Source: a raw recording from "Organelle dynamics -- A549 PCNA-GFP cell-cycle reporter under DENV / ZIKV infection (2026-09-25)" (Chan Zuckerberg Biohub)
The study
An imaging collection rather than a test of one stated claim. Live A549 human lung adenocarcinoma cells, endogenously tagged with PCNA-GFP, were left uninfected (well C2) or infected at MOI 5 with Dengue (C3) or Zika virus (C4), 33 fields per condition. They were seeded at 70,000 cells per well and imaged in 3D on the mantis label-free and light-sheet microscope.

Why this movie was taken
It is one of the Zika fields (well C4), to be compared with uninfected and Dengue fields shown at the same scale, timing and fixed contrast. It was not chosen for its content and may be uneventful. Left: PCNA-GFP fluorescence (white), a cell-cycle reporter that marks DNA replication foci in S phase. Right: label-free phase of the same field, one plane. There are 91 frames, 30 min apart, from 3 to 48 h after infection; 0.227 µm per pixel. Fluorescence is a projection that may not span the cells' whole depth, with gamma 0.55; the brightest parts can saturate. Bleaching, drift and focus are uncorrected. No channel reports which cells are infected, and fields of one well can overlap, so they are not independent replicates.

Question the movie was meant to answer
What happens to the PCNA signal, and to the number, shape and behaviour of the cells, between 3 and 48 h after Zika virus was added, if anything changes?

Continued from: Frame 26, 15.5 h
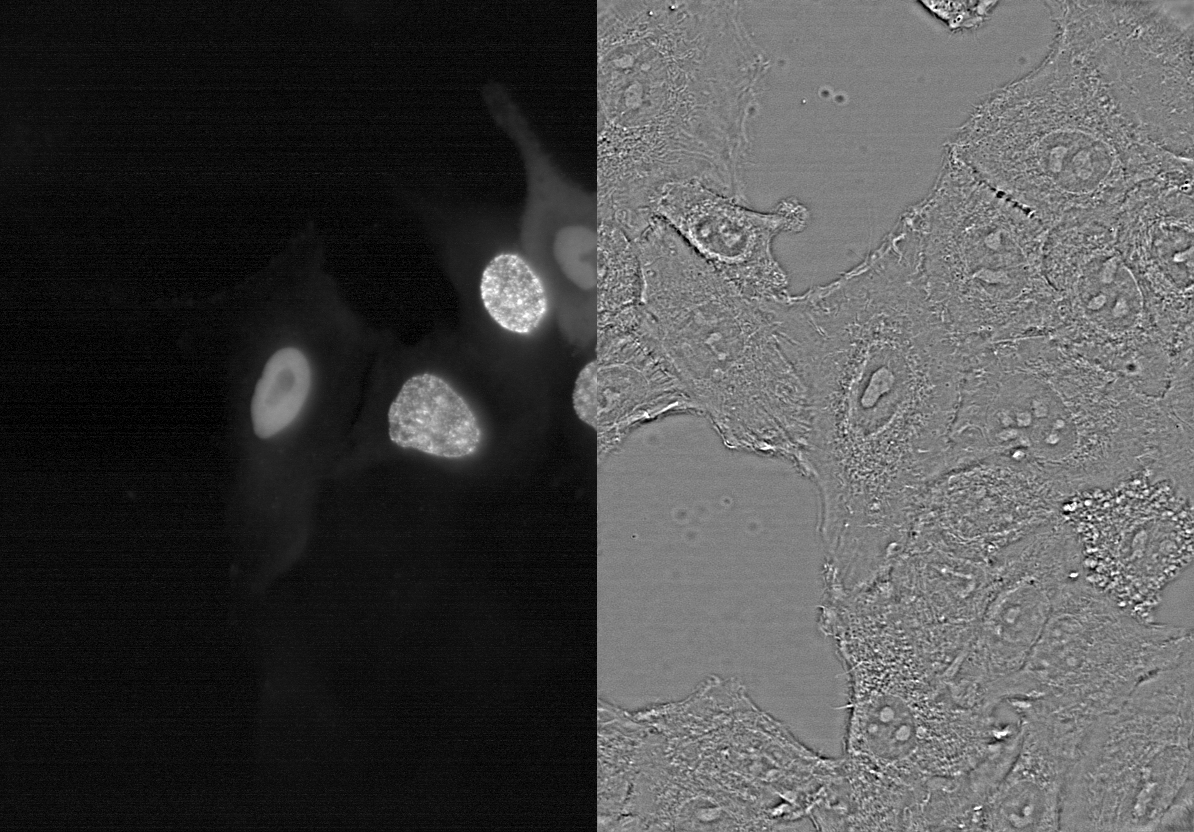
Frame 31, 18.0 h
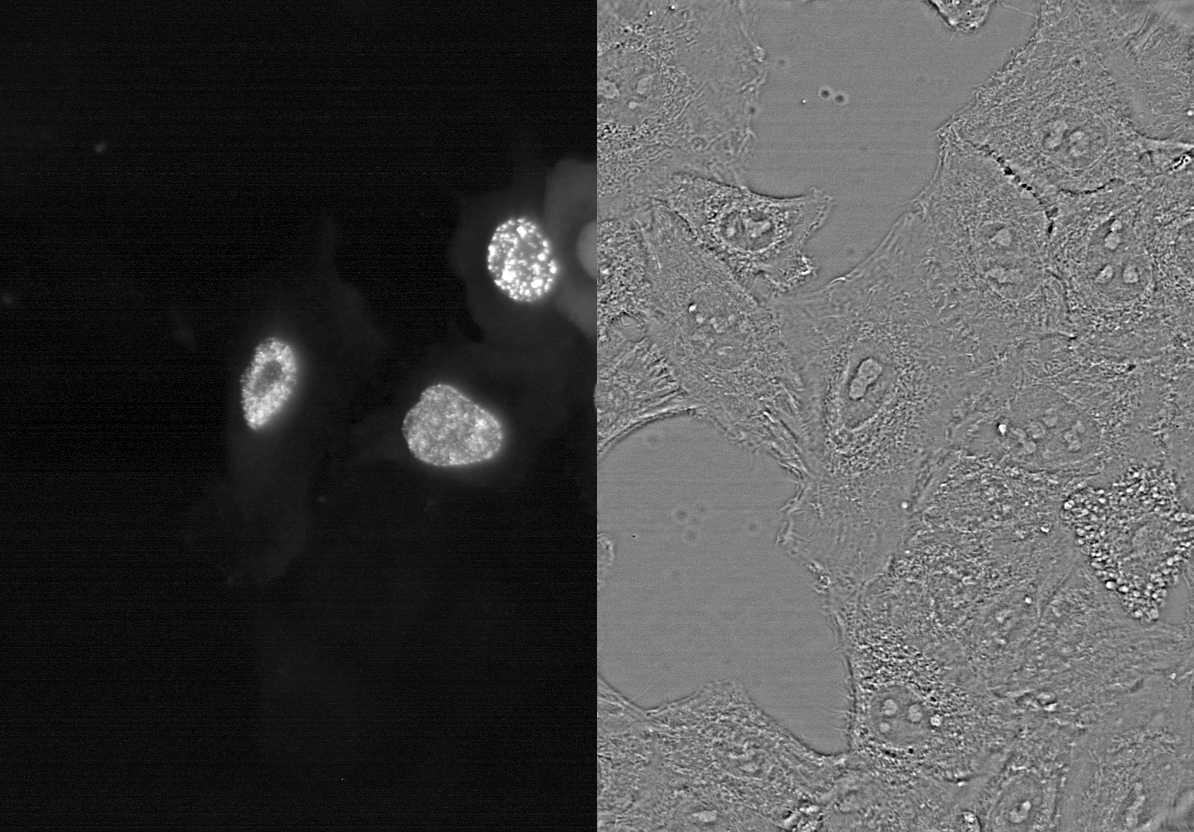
The elongated cell has ended its long G1 and begun replicating its DNA. Its nucleus stayed smooth until 16.5 h, showed faint PCNA speckles at 17.0 h, and by 17.5 h was crowded with bright foci around the spared nucleolus. This confirms that it was in G1 and not G2, and rules out lasting quiescence. Its observed smooth phase of at least 13.5 h contrasts with the daughters' 3.5 h G1, so commitment varies widely here, probably with inherited CDK activity and p21. The cell also sent a ruffling protrusion into the lower gap at 17.0 h, which flattened into a lamella.

The neighbour, about 10.5 h into S, has reached a late pattern: its puncta have coarsened into fewer, larger foci, as expected when clamps concentrate on late-replicating heterochromatin. The first daughter, 8.5 h in, keeps finer foci, a thin rim and a few brighter clusters. Its sister has nearly left the field.

The recently divided cell has retracted its long protrusion and remains free of foci. No division is evident, and the granular cell stays attached.

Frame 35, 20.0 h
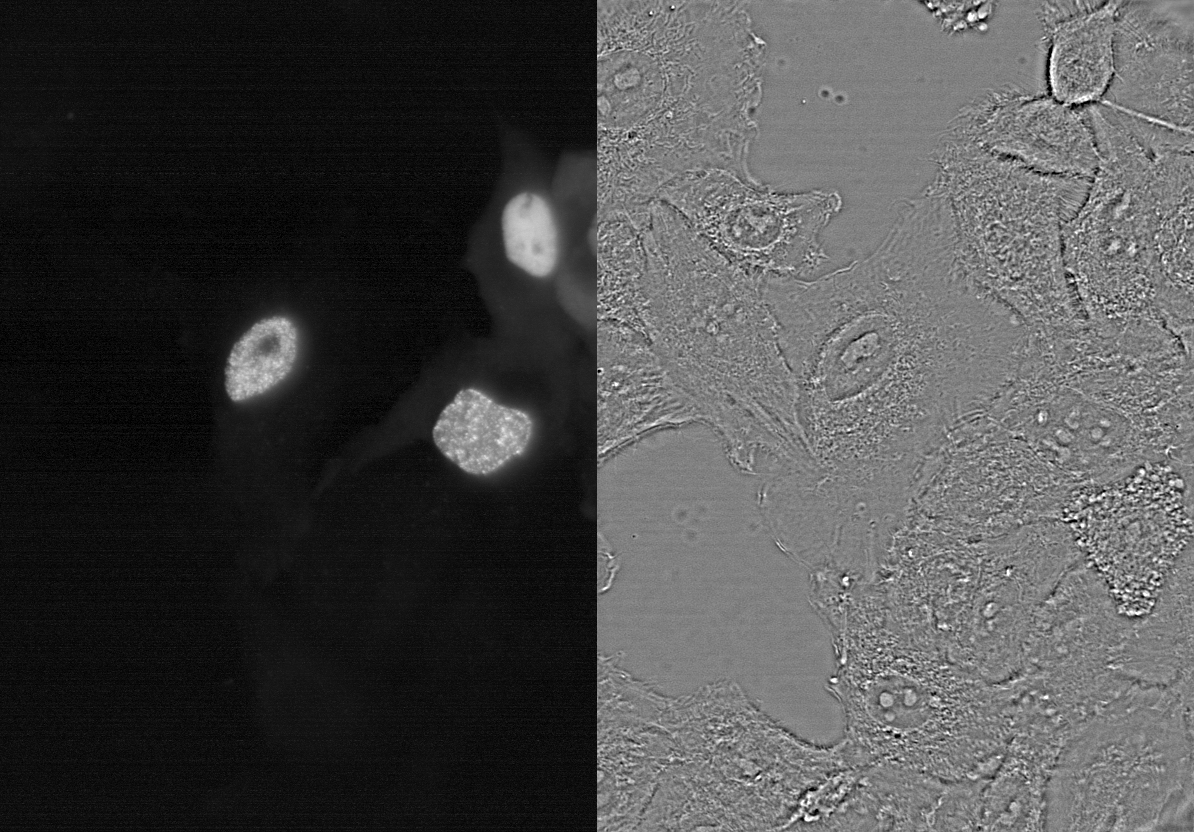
The neighbour that entered S phase at 7.5 h has finished replicating and is now in G2. Its foci coarsened into large clusters at 18.5 h, only a few pinpoint spots remained at 19.0 h, and by 19.5 h PCNA was smooth and excluded only from the nucleoli. S phase therefore lasted about 11.5 h, ending in a rapid release of clamps as the last heterochromatin was copied. The nucleus stays bright, so PCNA has largely returned to the nucleoplasmic pool and has not been lost.

The first daughter, about 10.5 h into S, shows sharper puncta and rim foci, consistent with mid-to-late replication, while its cell draws out a tapered tail. The elongated cell keeps dense, fine foci typical of early S.

At the upper right, an unlabelled cell retracted at 19.5 h and by 20.0 h is compact and tethered by fibres. This could be mitotic rounding or contraction; a fringed body beneath it might be a sister or a neighbour. An adjacent cell has also pulled back its margin. The granular cell persists.

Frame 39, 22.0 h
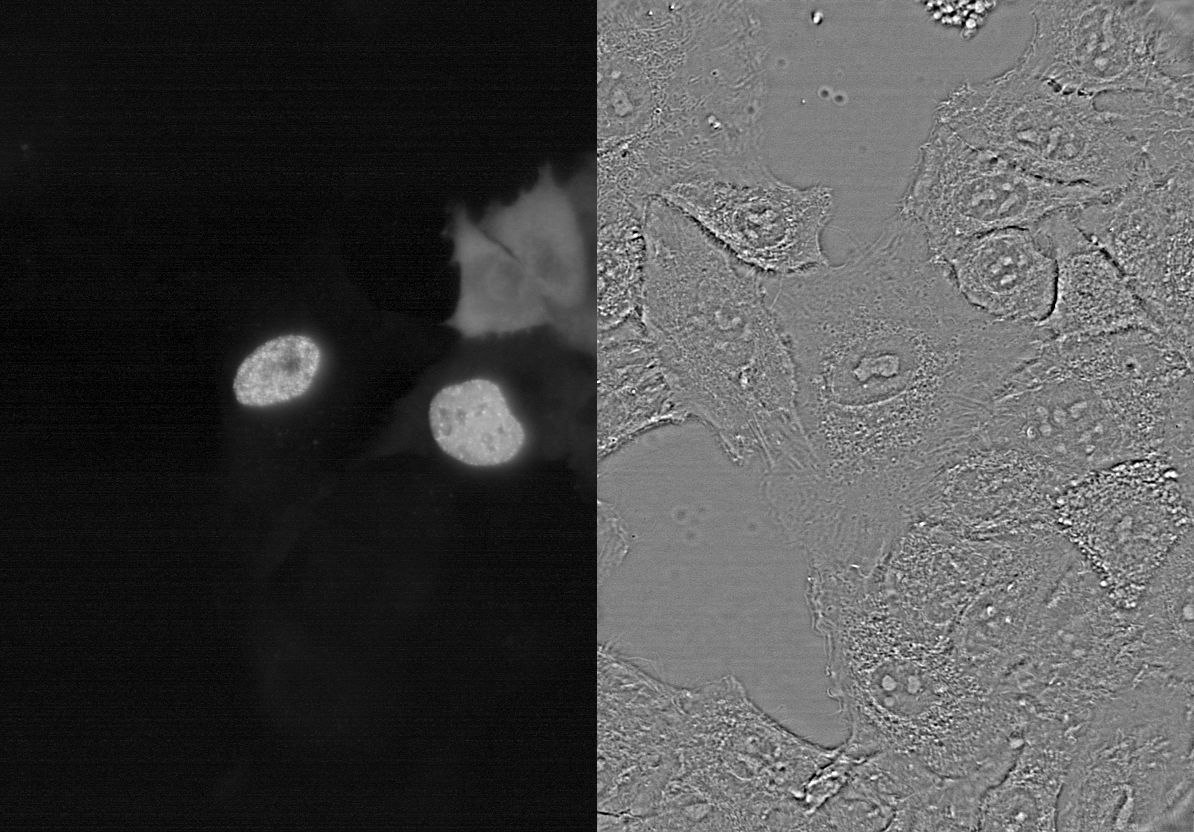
The neighbour that reached G2 at 19.5 h has divided. By 20.5 h its nuclear envelope had broken down, spreading PCNA through the rounding cell, so G2 lasted about 1 h. It was still spherical at 21.0 h, and two blebbing daughters had separated by 21.5 h. By 22.0 h they are flattening, but PCNA is barely concentrated in their nuclei, probably because import has only just resumed.

An unlabelled cell beside it rounded with a visible metaphase plate at 20.5 h, split by 21.0 h and has respread. The compact upper-right cell and the fringed body beneath it flattened by 20.5 h, which favours a recent division over simple contraction.

The first daughter is losing its replication foci about 12.5 h after S entry. Its fine puncta and rim foci faded from 21.5 h, leaving smooth PCNA with a few faint spots, and never coarsened into the large late clusters its neighbour showed. This could be a rapid finish or a premature release of clamps from stalled forks. The elongated cell is still replicating. The granular cell has spread again and shows its nucleus, further weakening imminent death. Cycling therefore continues in this exposed field.

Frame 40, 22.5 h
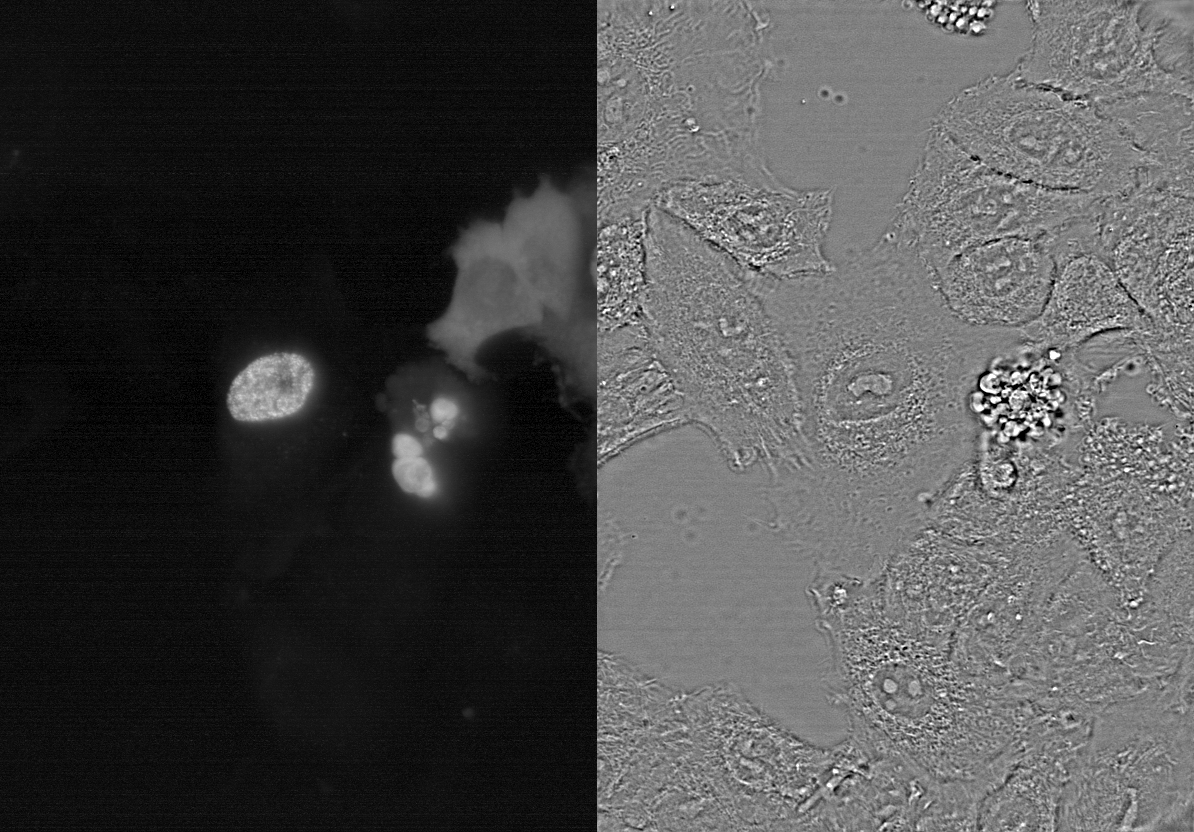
The first daughter has died abruptly just after its replication foci faded, most likely by apoptosis. Its large nucleus, smooth apart from a few residual foci at 22.0 h, has broken within 30 min into several bright, compact PCNA globules, while its flat body has shrunk into a cluster of blebs. Mitosis would have spread PCNA through the rounded cell; instead the cytoplasm stays dim and the signal is held in the fragments, the largest of them in a smaller body beside the main cluster. Caspase-driven cortical contraction and nuclear breakdown probably underlie this. Its retraction exposes bare substrate beside its neighbours. Zika, replication stress or spontaneous death could each be the trigger.

The newly divided neighbours have spread further, but neither has a PCNA-bright nucleus. In the nearer one PCNA is weak across a round zone about 14 µm wide; this is probably crowded perinuclear cytoplasm, with a small nucleus hidden inside it at nearly the same brightness. An hour after separation, import therefore lags behind that of the 6.0 h daughters, for unknown reasons. The elongated cell is still replicating, 5 h into S.

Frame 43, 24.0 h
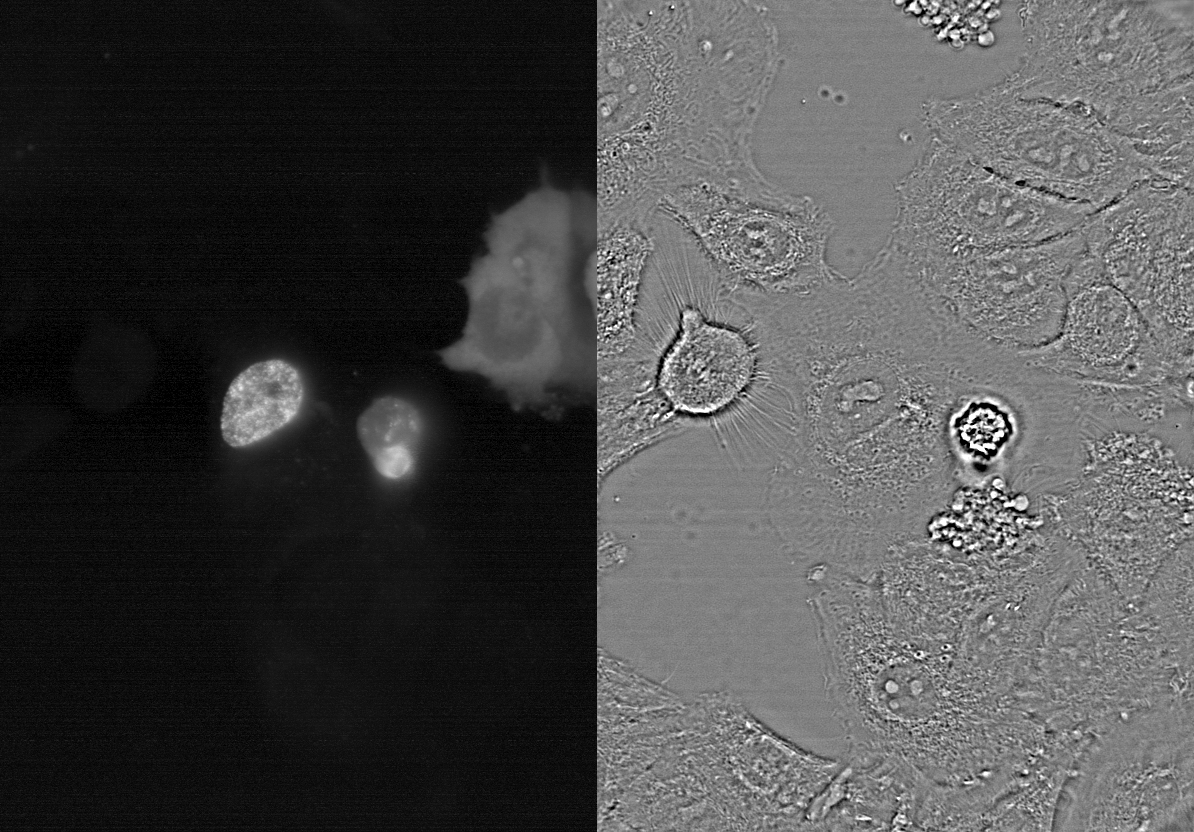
The dead daughter is completing an apoptosis-like collapse, and death may be spreading locally. Its PCNA-filled nuclear fragments stay beside a shrinking, blebbed remnant that has tightened into a small refractile sphere by 24.0 h. PCNA in the remnant's body is now diffuse with a few specks, so some has probably leaked from the broken nucleus. Just below, a cell with no clear PCNA signal was still flat at 23.5 h and is replaced at 24.0 h by a beaded cluster, most likely a second blebbing death, though shed debris is possible. Neither need be caused by Zika.

Meanwhile a spread cell on the left has rounded within 30 min on long retraction fibres, with very faint PCNA throughout it, so it is probably entering mitosis.

About 2.5 h after separating, the paired daughters are still importing PCNA slowly. In the nearer one a small nucleus with dark nucleolar spots now shows inside the PCNA-poor perinuclear zone, only about as bright as the outer cytoplasm. Its sister's nucleus is beginning to brighten. Uninfected daughters can also be slow, with nuclei only slightly brighter than cytoplasm 2 h after division, so this alone is not abnormal. The elongated cell is still replicating, about 7 h into S, with sharper puncta and rim foci.

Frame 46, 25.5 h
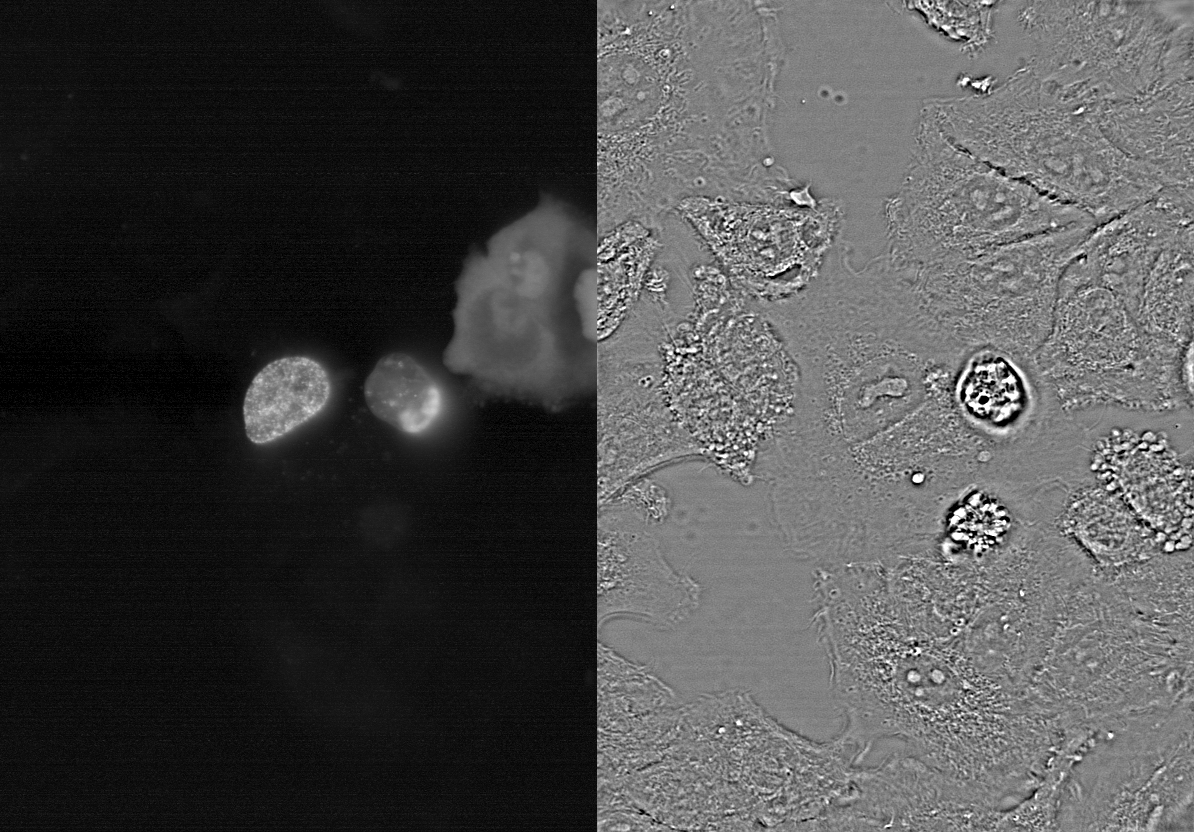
The cell that rounded on retraction fibres has divided, confirming mitosis even as neighbours die. By 24.5 h it was two blebbing daughters, and by 25.0 h they had spread into a flat, beaded mass, as adhesion returned and the cortex relaxed. A granular cell at the right edge was spread at 24.5 h, then became two rounded, blebbing bodies by 25.0 h, which are partly spread at 25.5 h. That favours another quick division over death, though their sizes are unequal and beaded margins already reached the field edge there, so one body may be an incoming neighbour.

The dead daughter's fragments have merged into one sphere, where PCNA is now a bright crescent with specks in a diffuse haze, probably lingering chromatin debris within a leaky corpse. The beaded cluster below has compacted and not respread, supporting a second death over shed debris.

The elongated cell is about 8.5 h into S, with fine puncta and a sharp rim, so mid S. The paired daughters now differ. One nucleus, with a small bright body beside it, has been about 1.4 times as bright as its cytoplasm since 24.5 h; the nearer daughter's small nucleus still only matches its outer cytoplasm 4 h after division, set in a wide PCNA-poor zone. Import or retention is therefore lagging in one sister and not the other.

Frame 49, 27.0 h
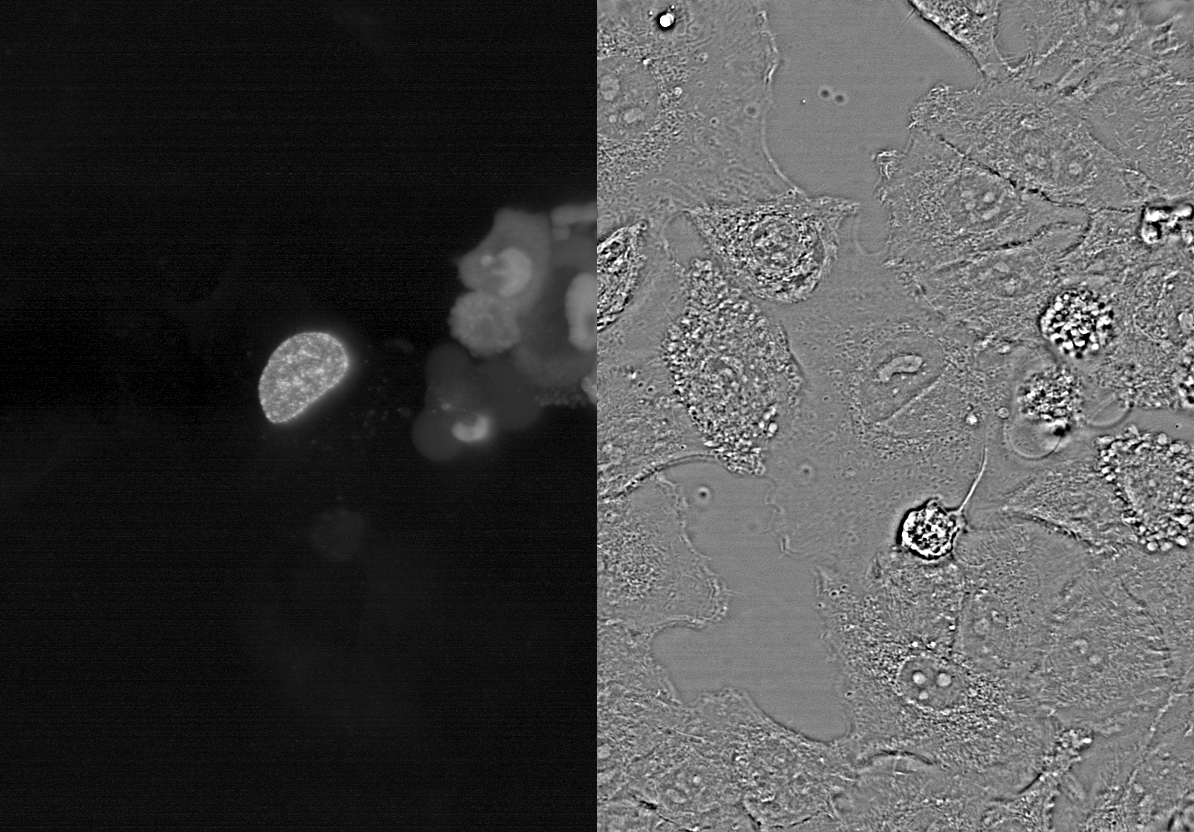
A third cell has died, apparently the daughter from the 21.5 h division whose nucleus had not accumulated PCNA. It was still flat at 25.5 h, by 26.0 h its body had contracted into bleb clusters, and it is now a compact beaded ball with diffuse PCNA. Its weak nuclear PCNA and wide PCNA-poor perinuclear zone may have been early signs of a failing cell, though that is a guess; packed organelles or viral replication membranes could make such a zone, and no marker distinguishes them. The adjoining labelled cell, probably its sister, stays attached and its nucleus is increasingly brighter than its cytoplasm, so the import lag was not shared. Another labelled, blebbed body has appeared at the field edge and may be a further death.

The first corpse has swollen into smooth, translucent balloons by 27.0 h. Dim PCNA fills them while the bright crescent shrinks, which fits secondary necrosis: ion control fails, water enters and nuclear contents disperse.

The elongated cell is still in mid S, 9.5 h in. Deaths now cluster locally; Zika is plausible but unproven.

